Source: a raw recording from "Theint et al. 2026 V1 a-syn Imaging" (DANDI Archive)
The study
Lewy body dementias involve alpha-synuclein aggregates in cortical neurons and impaired visual perception. The authors injected primary visual cortex (V1) of Thy1-jRGECO1a mice with alpha-synuclein pre-formed fibrils, which seed aggregates, or a control solution, then imaged the awake mice through a cranial window over the following months.

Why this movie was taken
It is one of many recordings of spontaneous or grating-evoked activity. Here an awake, head-fixed mouse faces a black screen 8 months after injection; the file does not say which injection it got. Two-photon imaging, upper layers of V1, depth not given. Left: jRGECO1a fluorescence, a red calcium indicator that brightens when neurons and their processes fire; it does not report aggregates. Right: same field, dF/F against each pixel's 30th percentile, 0% (black) to +60% (white); faint flickering grain is photon noise. Pixels 1.1 µm. The excerpt is 600 of 3000 raw frames (10 Hz), 4 averaged per frame: 150 frames, 0.4 s apart, 0 to 59.6 s. Frames were rigidly aligned; motion in depth remains and bleaching is uncorrected. The clip was not chosen for its content and may be uneventful.

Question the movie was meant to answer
What spontaneous activity, if any, occurs in this field without a visual stimulus, where and when?

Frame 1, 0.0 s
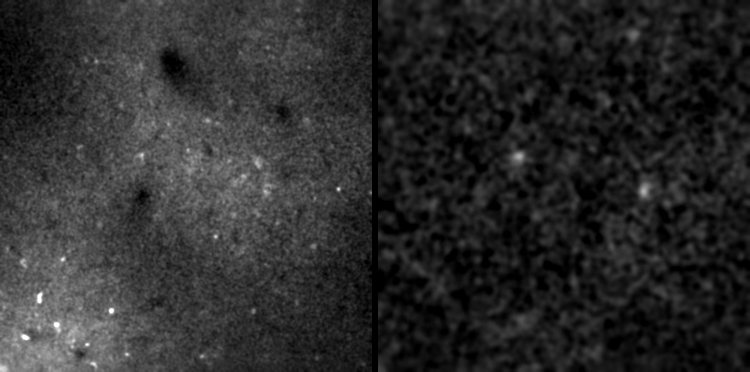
This is the upper part of mouse V1, where excitatory neurons carrying the Thy1-driven jRGECO1a send dendrites and axons through a dense neuropil. When a neuron fires, calcium enters through voltage-gated channels, binds the indicator and brightens it; pumps and exchangers then clear the calcium. In Thy1-jRGECO1a lines the signal halves within about 0.11 to 0.18 s after the last visual response peak (PMC6181368), so a brief burst should nearly vanish within one or two 0.4 s frames, and a longer signal implies continued firing. An awake cortex facing a black screen still fires, driven by recurrent, thalamic and behavioural-state inputs. The recording asks where and when that happens eight months after injection of fibrils or control solution; it cannot show aggregates or tell us which was given.

At the start, the network is mostly quiet, with activity confined to a few sites. Two compact spots stand above baseline in dF/F, each coinciding with a small bright structure in the raw image, and a third near the field's upper edge is fainter. They are probably small somata or dendrites already in a calcium transient, whose onset we missed. The surrounding neuropil shows no coordinated rise. The brightest puncta, clustered in one corner, have no matching dF/F signal, so their brightness is not current firing; they may be lipofuscin or indicator stored in lysosomes, where jRGECO1a is known to collect (PMC4846379). The dark gaps are probably blood vessels, which lack indicator.

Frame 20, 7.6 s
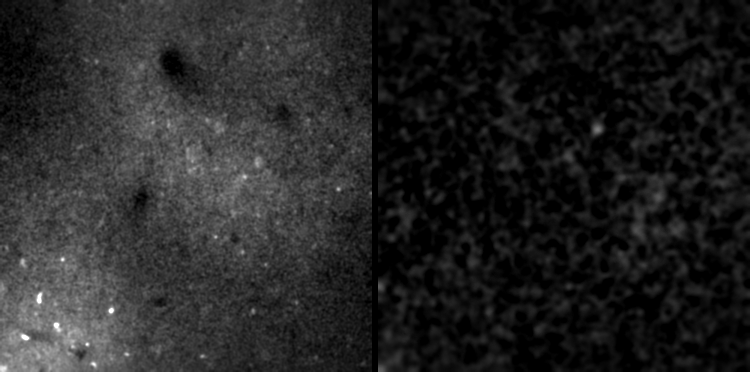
The network stays sparsely active: single sites brighten briefly, one after another, and no local event spreads across the field. Both bright sites from the start are back near baseline by 1.2 s, and the small raw structures beneath them fade too. A different site below the centre has by then flared at 0.4 and 0.8 s, about 50% above its surroundings at its peak, and ended. This fits calcium being cleared after brief firing.

Another site, near the earlier right-hand one, lights up at 2.4 s and is gone by 4.0 s. One nearer the large vessel is bright at 6.4 s but not at 7.6 s, when a compact spot stands out farther from it. These are probably separate dendrites or small cells, each driven by its own inputs.

The neuropil's shared signal swings more than the local sites would suggest: it drops to about 10% below its average at 5.6 s and is raised everywhere by 7.2 s. Pooled input to many dendrites and axons could do this. The fine pattern of puncta barely changes meanwhile, so depth motion is not an obvious cause.

The corner puncta show no dF/F of their own beyond that of the neuropil around them, supporting the view that they do not report firing. Their steady look in the raw image proves little, because the brightest are at the display's limit.

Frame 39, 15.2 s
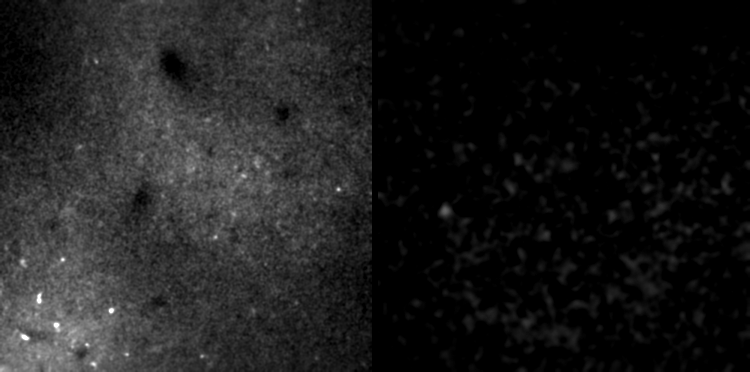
The cortex still fires sparsely, but several sites now brighten together, some of them for a second time, and the neuropil wavers over large areas. At 8.8 s three compact spots stand out in a loose row on the left, below the large vessel, with two weaker ones on the right. They could be neighbouring dendrites sharing input, or parts of one branching cell. They are mostly gone by 10.0 s, when one site on the right stands out.

At 10.4 s both sites that were bright at the very start light up again together, along with the one beside the large vessel from 6.4 s. The same few structures are therefore reactivated rather than new ones each time. At 10.8 s a site near the lower edge gives a strong local signal, and it flickers again around 12.0 to 12.8 s. The right-hand site from 10.0 s returns at 12.8 to 14.0 s. Cells receiving recurring input would behave this way.

The diffuse signal is raised on the left at 8.8 s, nearly everywhere at 10.0 s, and on the upper right at 12.8 s, then falls low by 15.2 s. Waxing and waning population input is the likelier cause, since the fine pattern of puncta and outlines holds through the interval, so neither these swings nor the repeats need tissue moving in depth.

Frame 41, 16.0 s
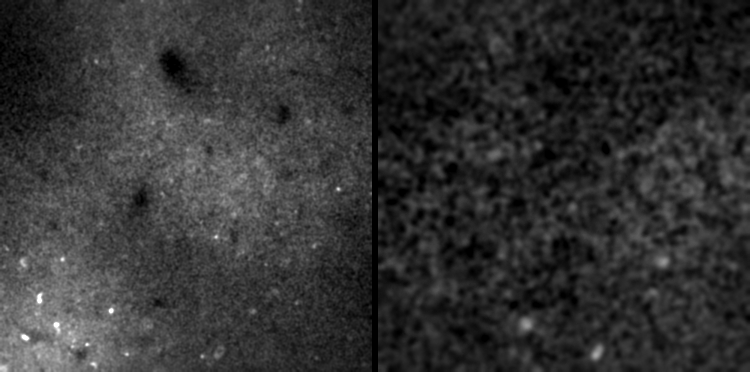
The neuropil's signal rises across the field within 0.8 s of its low point. It returns over the centre and right at 15.6 s, while the far left stays dark, and almost everywhere by 16.0 s, strongest in a diffuse patch on the right. A shared volley of input to many fine dendrites and axons could do this, and jRGECO1a is fast enough to follow it. By 16.0 s three compact sites also stand out in the lower half, while the one bright at 15.2 s is already gone.

The lowest site matches a small oval outline in the raw image. It is probably a small soma or thick dendrite cut across, its rim brighter because the indicator is excluded from the nucleus. The site beside it on the left is the one that flared at 10.8 s, so at least one of the three is a reactivation.

The fine pattern of puncta and outlines at 16.0 s matches the preceding seconds as well as any frame does. A shift in depth large enough to bring new structures into view is therefore unlikely, which makes shared activity the better reading of both the broad rise and the new sites, though very small shifts cannot be excluded.

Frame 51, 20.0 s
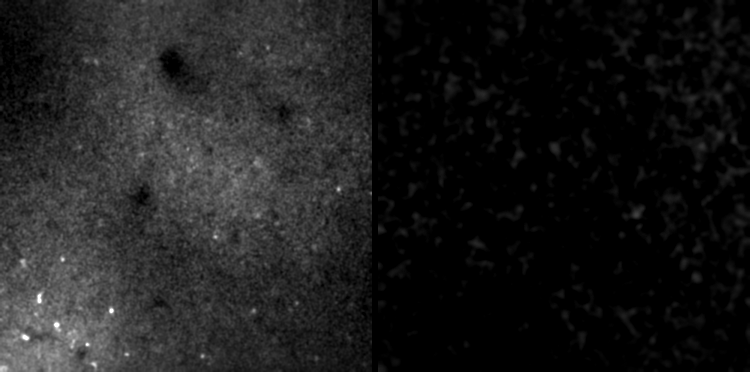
The cortex keeps firing sparsely, mostly by reusing sites, while the shared neuropil signal falls, rises and falls again. By 16.8 s all three sites from 16.0 s are dark or nearly so, as expected when brief firing stops and calcium is cleared.

At 18.0 s two compact spots stand out beside the large vessel and a third on the right. The brighter of the pair was active at 8.8 s and the right-hand one at 10.0 and 12.8 to 14.0 s. At 18.4 s a site right of centre gives the strongest local signal of this interval, together with the one beside the large vessel from 6.4 and 10.4 s. At 18.8 s two others brighten, one near the centre and one beside the lower vessel. Both are still visible at 19.2 s, although the surrounding signal has dropped, and gone at 20.0 s. That persistence favours local calcium entry, probably in small dendritic segments or cells firing for about a second.

The neuropil peaks over the centre and right at 18.8 s, then drops nearly everywhere by 20.0 s, least on the right. Waning shared input explains this best, because the fine structure of the field stays the same. Only a faint trace remains at 20.0 s where the right-hand 18.0 s spot was.

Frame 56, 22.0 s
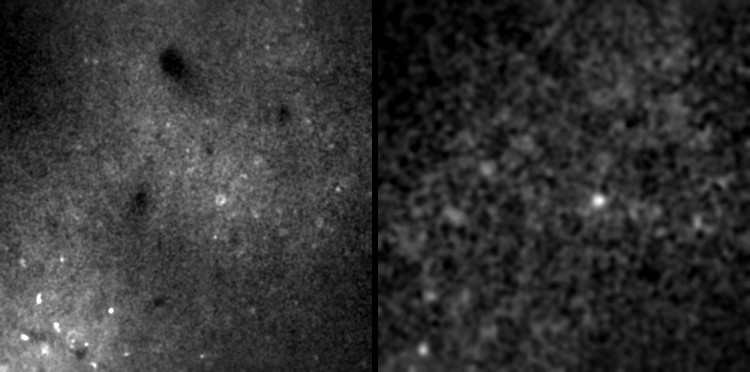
One small cell now produces the most distinct local signal since the start, and the neuropil brightens around it. At 22.0 s a ring appears near the centre of the raw image, nearly 50% above its surroundings, matching the strongest dF/F spot. It is probably a soma whose cytoplasm filled with calcium during a burst, around a nucleus from which the indicator is excluded. A faint outline of the same cell is present in the preceding 20 s when frames are averaged, and the fine pattern around it is unchanged at 22.0 s. The cell was therefore already in the imaged plane, so a burst is much likelier than a new depth.

A second, soft, soma-sized structure among the corner puncta lights up at the same moment and just as strongly. Weaker spots appear on the left, while the diffuse signal rises across the field from its low at 21.6 s. Shared input could recruit all of these together.

Before this, activity stayed weak but repetitive. The right-hand site from 18.0 s brightened again at 20.4 s, an elongated spot near the lower edge showed at 21.2 s, and a site near the right edge flared at 21.6 s for at least the fourth time, after 8.8, 13.2 and 17.2 s. These look like a few cells or dendrites with recurring input.

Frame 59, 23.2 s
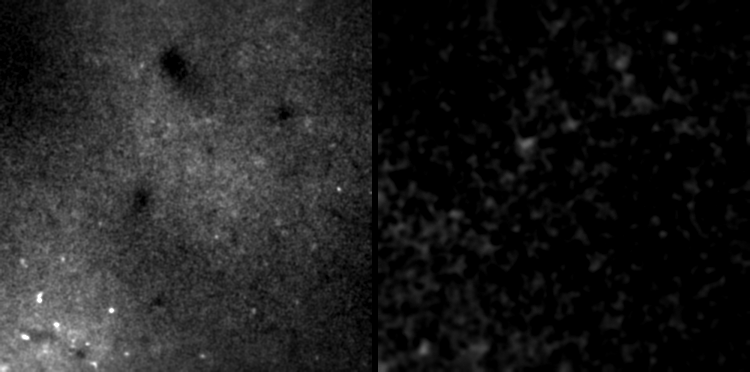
The brain moves in depth just as the cortex reaches a peak of activity. The fine pattern of puncta and outlines that had held for 22 s starts to change at 22.4 s and no longer matches it at 22.8 s, while slow sideways drift stays negligible. The mouse probably moved, since such motion accompanies behaviour in awake animals (PMC7318612).

At 22.4 s two neighbouring sites between the large and lower vessels brighten strongly as the diffuse signal peaks. The elongated one, already faintly active at 22.0 s, is nearly gone by 22.8 s. Its neighbour lingers to 23.2 s against an almost dark field. They may be cells or dendrites sharing input, although the shift began in the same frame and could have exposed part of their signal.

The ring halves at 22.4 s and is gone by 22.8 s, in keeping with a somatic transient, but its final loss coincides with the shift. The soft structure among the corner puncta gives firmer evidence: it fades smoothly from 47% at 22.0 s to 30% at 23.2 s, straight through the shift, as a cell with tapering firing should. The neuropil drops first on the right, then almost everywhere, from waning shared input, motion or both.

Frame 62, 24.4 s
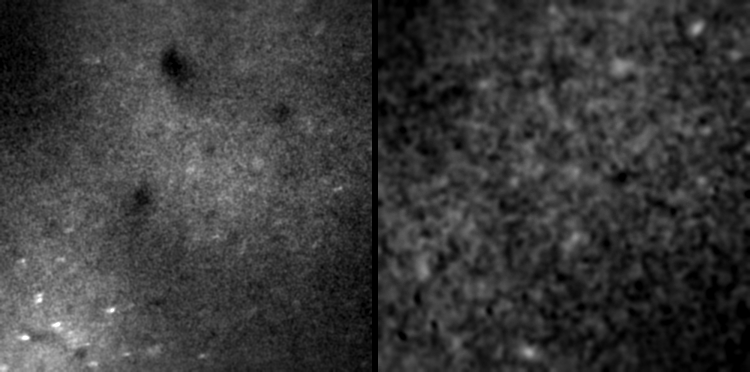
The neuropil's shared signal bottoms out at 23.6 s, then recovers across nearly the whole field, weakly at 24.0 s and strongly by 24.4 s. A volley of recurrent or thalamic input reaching many dendrites and axons could do this, perhaps with a change in arousal. However, the brain is also moving: at 24.4 s the fine puncta are streaked or doubled sideways and the smaller central vessel blurs. In awake mice, movement and cortical activation often occur together, so this rise may be activity, displacement or both.

Local sites stand out above it. One beyond the smaller vessel is visible at 23.2 s, ill-defined at 23.6 s and clearest at 24.4 s, probably a dendrite or small soma active more than once. New spots near the upper right corner and the lower edge appear only at 24.4 s, so motion could have revealed them. The neighbour from 22.4 s leaves only a weak, diffuse patch through 24.0 s, then merges into the general rise.

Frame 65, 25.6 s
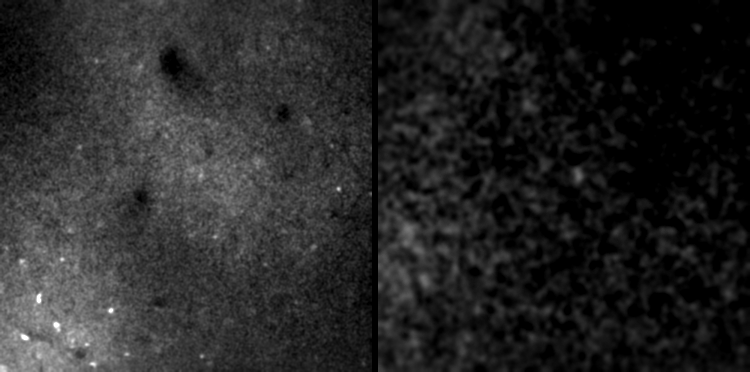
The neuropil's shared signal peaks at 24.8 s, about 13% above its average in the raw image and strongest in the lower left, then drains from right to left, leaving the right nearly dark by 25.6 s. Because the fine puncta are compact again at the peak, sideways displacement alone cannot explain the rise, which is compatible with a volley of input to many dendrites and axons, perhaps tied to movement or arousal. The fall over about 0.8 s is plausible for input that wanes gradually. Yet the tissue still sits at a different depth from the first 22 s, so a shift or tilt could help produce both the rise and the side-to-side difference.

The upper-right spot stays bright from 24.4 to 25.2 s and is weaker but not gone at 25.6 s. It has stood out only since the tissue moved, and longer than one brief burst should last, so a structure brought into focus explains it at least as well as firing. The lower-edge spot is weaker at 24.8 s and gone by 25.2 s, so it remains ambiguous. A site on the far left is bright at 24.8 and 25.2 s, then fades into a diffuse patch. Near the centre, a spot matching a fine raw punctum stays visible at 25.6 s, perhaps a small dendritic or axonal segment still active.

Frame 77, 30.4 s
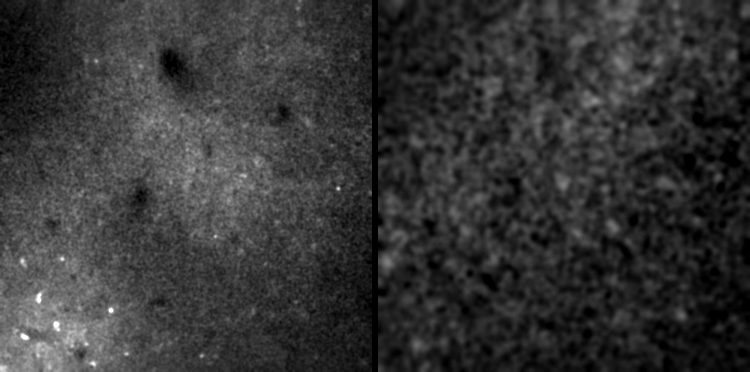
The neuropil's shared signal drains to almost nothing across the field by 26.4 s, then rebuilds over about four seconds, slower than earlier swings. It is still weak at 27.2 s, patchy at 28.0 and 28.8 s, broad by 29.6 s and strongest at 30.4 s, especially between the large vessel and the upper right. Gradually increasing recurrent, thalamic or arousal-linked input to many dendrites and axons could produce this. From about 27 s the fine structures drift into a new pattern, partway back toward the original one. The slow drift may add to the early rebuilding, but the pattern is largely settled by 29.6 s, when much of the rise still lies ahead.

Local firing stays sparse. The central spot from 25.6 s is gone by 26.4 s, and separate left-hand sites stand out at 27.2 and 28.0 s. A site below the centre appears at 28.8 s and is clearer at 29.6 s; it is the one that flared at 0.4 to 0.8 s, so the same cell or dendrite fires again half a minute later. Another lights up nearer the centre at 29.6 s and persists to 30.4 s. Both are probably small cells or dendritic segments with brief calcium transients.

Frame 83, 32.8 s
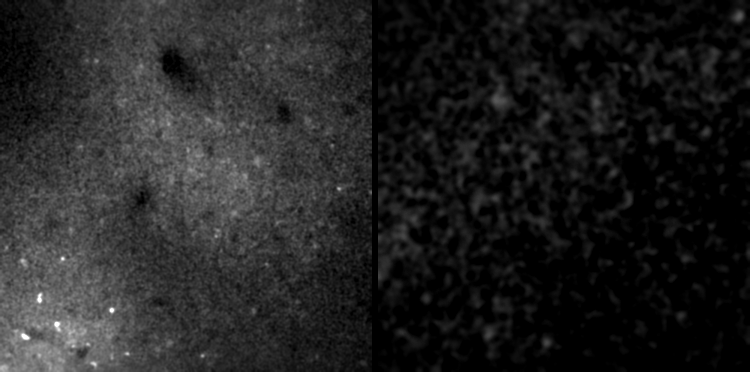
Two small cells now carry the clearest activity, while the shared neuropil signal falls, recovers and collapses. The one right of centre is faint at 30.8 s, builds through 31.2 s, peaks at about 40% around 31.6 to 32.0 s and is gone by 32.4 s. It is the same right-hand structure that was active at 0.0, 10.4 and 14.8 s. Its bright rim around a darker centre, faintly present throughout, marks it as a soma that fires repeatedly. The other, nearer the smaller central vessel, is weakly visible from 30.8 s, strongest at 32.0 to 32.4 s, and leaves at most a trace at 32.8 s. It too has a faint rim, so it is probably a small soma, and its persistence as the surrounding signal drops favours local calcium entry. Three spots in a row at the upper right stand out only at 32.0 s; they could be parts of one dendrite or separate cells.

The neuropil darkens first in the lower half by 31.2 s, recovers broadly by 32.0 s, then is nearly dark at the lower right by 32.8 s. The fine pattern of the field now holds steady, so waning input is a better explanation than a shift in depth.

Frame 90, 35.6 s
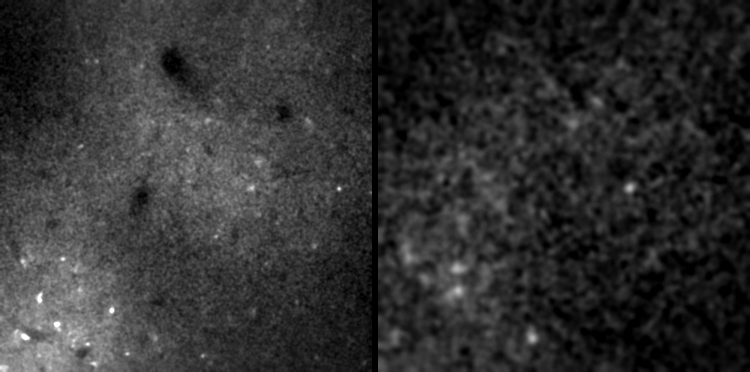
The neuropil's shared signal rises by 33.6 s, is almost gone at 34.4 and 34.8 s, then recovers centre and right first (35.2 s) and lower left last and strongest (35.6 s). Waning and renewed input could do this. The lower vessel looks compact at the low and more drawn out at 35.2 and 35.6 s, so a slight tilt may contribute, but the fine pattern of puncta and outlines otherwise holds.

Local activity is clearest beside the large vessel: a site faint at 32.8 s becomes a pair of spots at 33.2 s, an elongated streak at 33.6 s and a trace at 34.4 s. Because it outlasts the falling signal around it, this is probably a calcium transient in a short dendritic segment. A site near the smaller central vessel shows only at 33.6 s. At 34.0 s the soma right of centre fires again, about 40% above its surroundings, only two seconds after its last peak and while the neuropil is falling.

At 35.6 s new sites stand out: two near the corner puncta, one near the lower edge and one just left of the repeatedly active soma, matching a raw punctum and barely raised at 35.2 s. They could be cells or dendrites sharing input. The two near the corner puncta lie apart from the brightest ones, which show no dF/F of their own.

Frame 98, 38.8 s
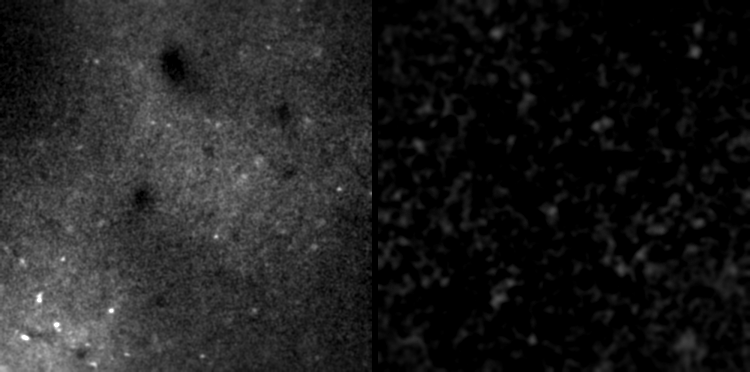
A small cell near the smaller central vessel now gives the strongest local signal so far, after the brain has moved in depth again. At 38.0 s the site last active at 32.0 to 32.4 s jumps from about 10% to over 70% above its surroundings, shows as a bright soma in the raw image, and falls to about 24% by 38.4 s. That is the rise and decay of a burst in a fast indicator.

The sites from 35.6 s are weaker or dark at 36.0 s. The upper one of the pair near the corner puncta then brightens again, strongest at 36.4 s, and stays raised at 36.8 and 37.2 s, dips, and returns at 38.0 s as a soft ring. It is probably a soma firing in bouts. However, the fine pattern of the field changes between 36.0 and 38.8 s toward the one seen just after 22.4 s, and the upper-right spot from 24.4 s reappears with it, so focus affects what is visible here. At 38.4 s several compact sites stand out, including the lower-edge one from 35.6 s, and leave traces at 38.8 s.

The neuropil favours the left and the top at 36.4 and 36.8 s, evens out by 38.4 s, then collapses. With the tissue displaced, waning input and depth motion or tilt cannot be separated here.

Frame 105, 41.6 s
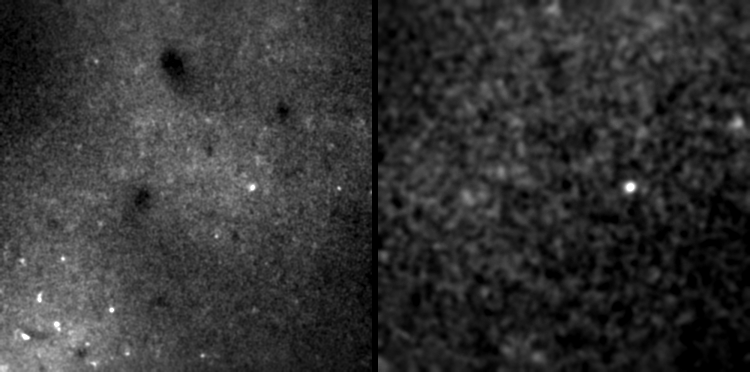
The neuropil stays near its baseline from 39.2 to 40.8 s, the longest low so far, apart from a partial return at the upper right at 40.4 s. Its shared signal is back by 41.2 s and stronger by 41.6 s, mainly on the left and along the top. Renewed recurrent, thalamic or arousal-linked input could do this.

During the low, a small site near the upper edge, right of centre, is visible from 39.6 to 40.8 s, so local calcium entry probably continues without the shared signal. As the neuropil recovers, two sites brighten at 41.2 s. The one between the large and lower vessels, matching a soft raw structure, is weaker by 41.6 s. The other, right of centre, is the site active at 35.6 s. It climbs from about 24% at 40.8 s to 43% and then 92% above its surroundings at 41.6 s, becoming the brightest compact signal so far and a round raw punctum. That stepwise rise fits a strong burst in a thick dendrite or small soma. The tissue has come back from its displaced position by about 39.6 s, and the fine pattern of the field holds through the rise, so a structure moving into focus is unlikely to explain it.

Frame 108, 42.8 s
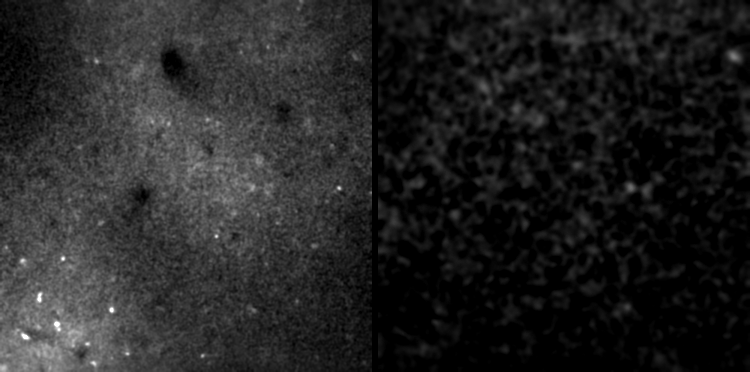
The bright site right of centre now decays stepwise as a calcium transient should. It stands about 92% above its surroundings at 41.6 s, 62% at 42.0 s and 33% at 42.4 s, leaves a residue at 42.8 s, and its raw punctum fades in step. Most of this fall comes while the surrounding neuropil stays raised, so it is not just the shared signal draining, and the fine pattern of the field is stable. The signal halves in roughly 0.5 s, slower than the 0.11 to 0.18 s measured in Thy1-jRGECO1a somata after visual responses (PMC6181368). Firing that tapers off after a strong burst, in a small soma or thick dendrite, is the likely reason.

The neuropil stays broadly active through 42.4 s, when weaker spots stand out around the large vessel and near the centre, perhaps dendrites sharing input. It then falls within 0.4 s, most completely in the lower half. That speed is within reach of this indicator if the input simply stops, so it does not require motion. A site near the upper right corner stands out at 42.8 s despite the fall.

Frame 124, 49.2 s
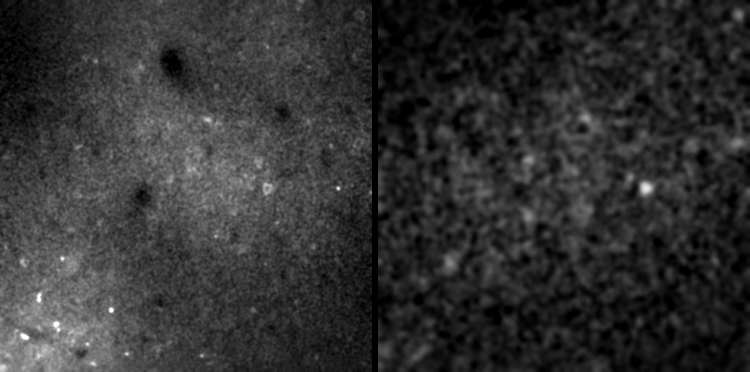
Several cell bodies brighten together at 49.2 s, and shared activity is more likely than a new depth. A crisp ring right of centre, roughly 10 µm across, matches the strongest dF/F spot; it is the soma active at 0.0, 31.6 and 34.0 s, beside the site that decayed at 42.8 s. Fainter rings show near the centre and along the right edge, and the one in the upper right corner also has its own dF/F spot. Averages over the preceding seconds already contain faint outlines of the main ringed cells, with indicator-poor nuclei, and the fine pattern of the field is unchanged at 49.2 s. The cells were therefore already in the plane, and have probably fired together as the neuropil's signal returned.

Before this, the soma right of centre and its neighbour lit together at 43.6 s, each about 35 to 45% above the surroundings, and the corner cell brightened from 44.8 to 45.6 s. Two sites in the lower left flared at 45.2 s.

The neuropil's shared signal is broad from 43.2 to 45.2 s, drains by 46.0 s except in the lower left, drops to about 10% below its average at 48.4 s, and returns broadly at 49.2 s. Waning, then renewed, input explains this best, since no change of focus accompanies the dip or the return.

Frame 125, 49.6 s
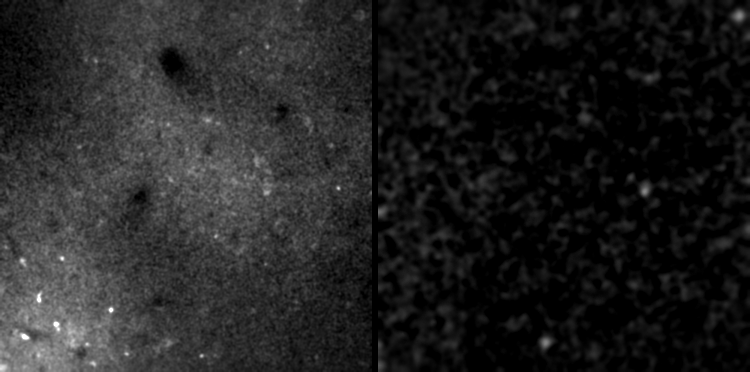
The neuropil's shared signal collapses within 0.4 s while two somata stay active, which separates local firing from the shared input. The cell right of centre keeps nearly the same excess over its surroundings, from about 44% to 38%, and part of its rim is still visible. The cell in the upper right corner rises further, from about 40% to 54%, as its surroundings darken. Both probably go on firing after the volley that lit the field at 49.2 s has ended.

The fainter rings near the centre and at mid-height on the right edge fade back with the neuropil. With an indicator that halves in under 0.2 s in Thy1 lines (PMC6181368), weakly active cells can dim this fast once input stops. The fine pattern of puncta and vessels is the same in both frames, so no return from another depth is needed.

A new site near the lower edge coincides with a faint raw structure, and is probably a cell or dendrite beginning to fire.

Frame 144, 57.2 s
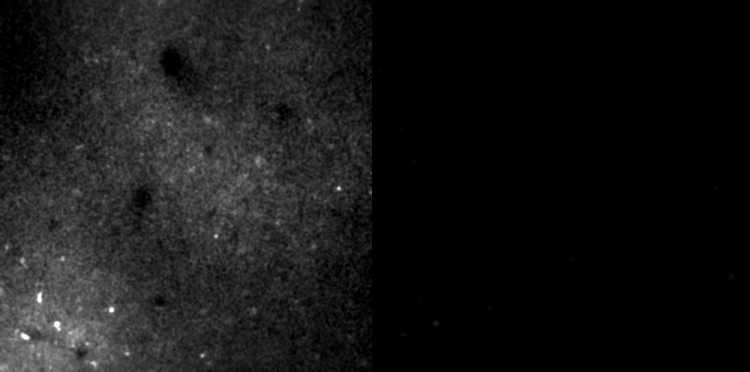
The neuropil's shared signal moves around the field and finally collapses to its deepest low so far. It favours the right at 50.8 s and the upper half at 52.0 s, is almost absent at 52.4 s, stronger on the left by 53.6 s, drains from the right and lower half by 54.8 s, rises broadly by 56.0 s, then is lost by 57.2 s, when the raw tissue is about 14% below its average. Waning input is the likeliest cause. The excess brightness of fixed puncta does not fall with the neuropil, so the recording itself has not dimmed, focus does not visibly change, and there is no steady decline over the minute that would suggest bleaching.

Local activity continues. The soma right of centre holds its signal to 50.0 s and is back near baseline by 50.8 s, while the corner cell peaks at 50.0 s and fades only by 51.6 s, a bout of about two seconds that outlasts any single burst. A site near the lower edge, last active at 10.8 to 16.0 s, fires again from 50.4 to 51.6 s. One among the corner puncta and one at the right edge flare at 51.2 to 51.6 s. Another above the large vessel, matching a faint raw structure, stands out at 53.6 s.

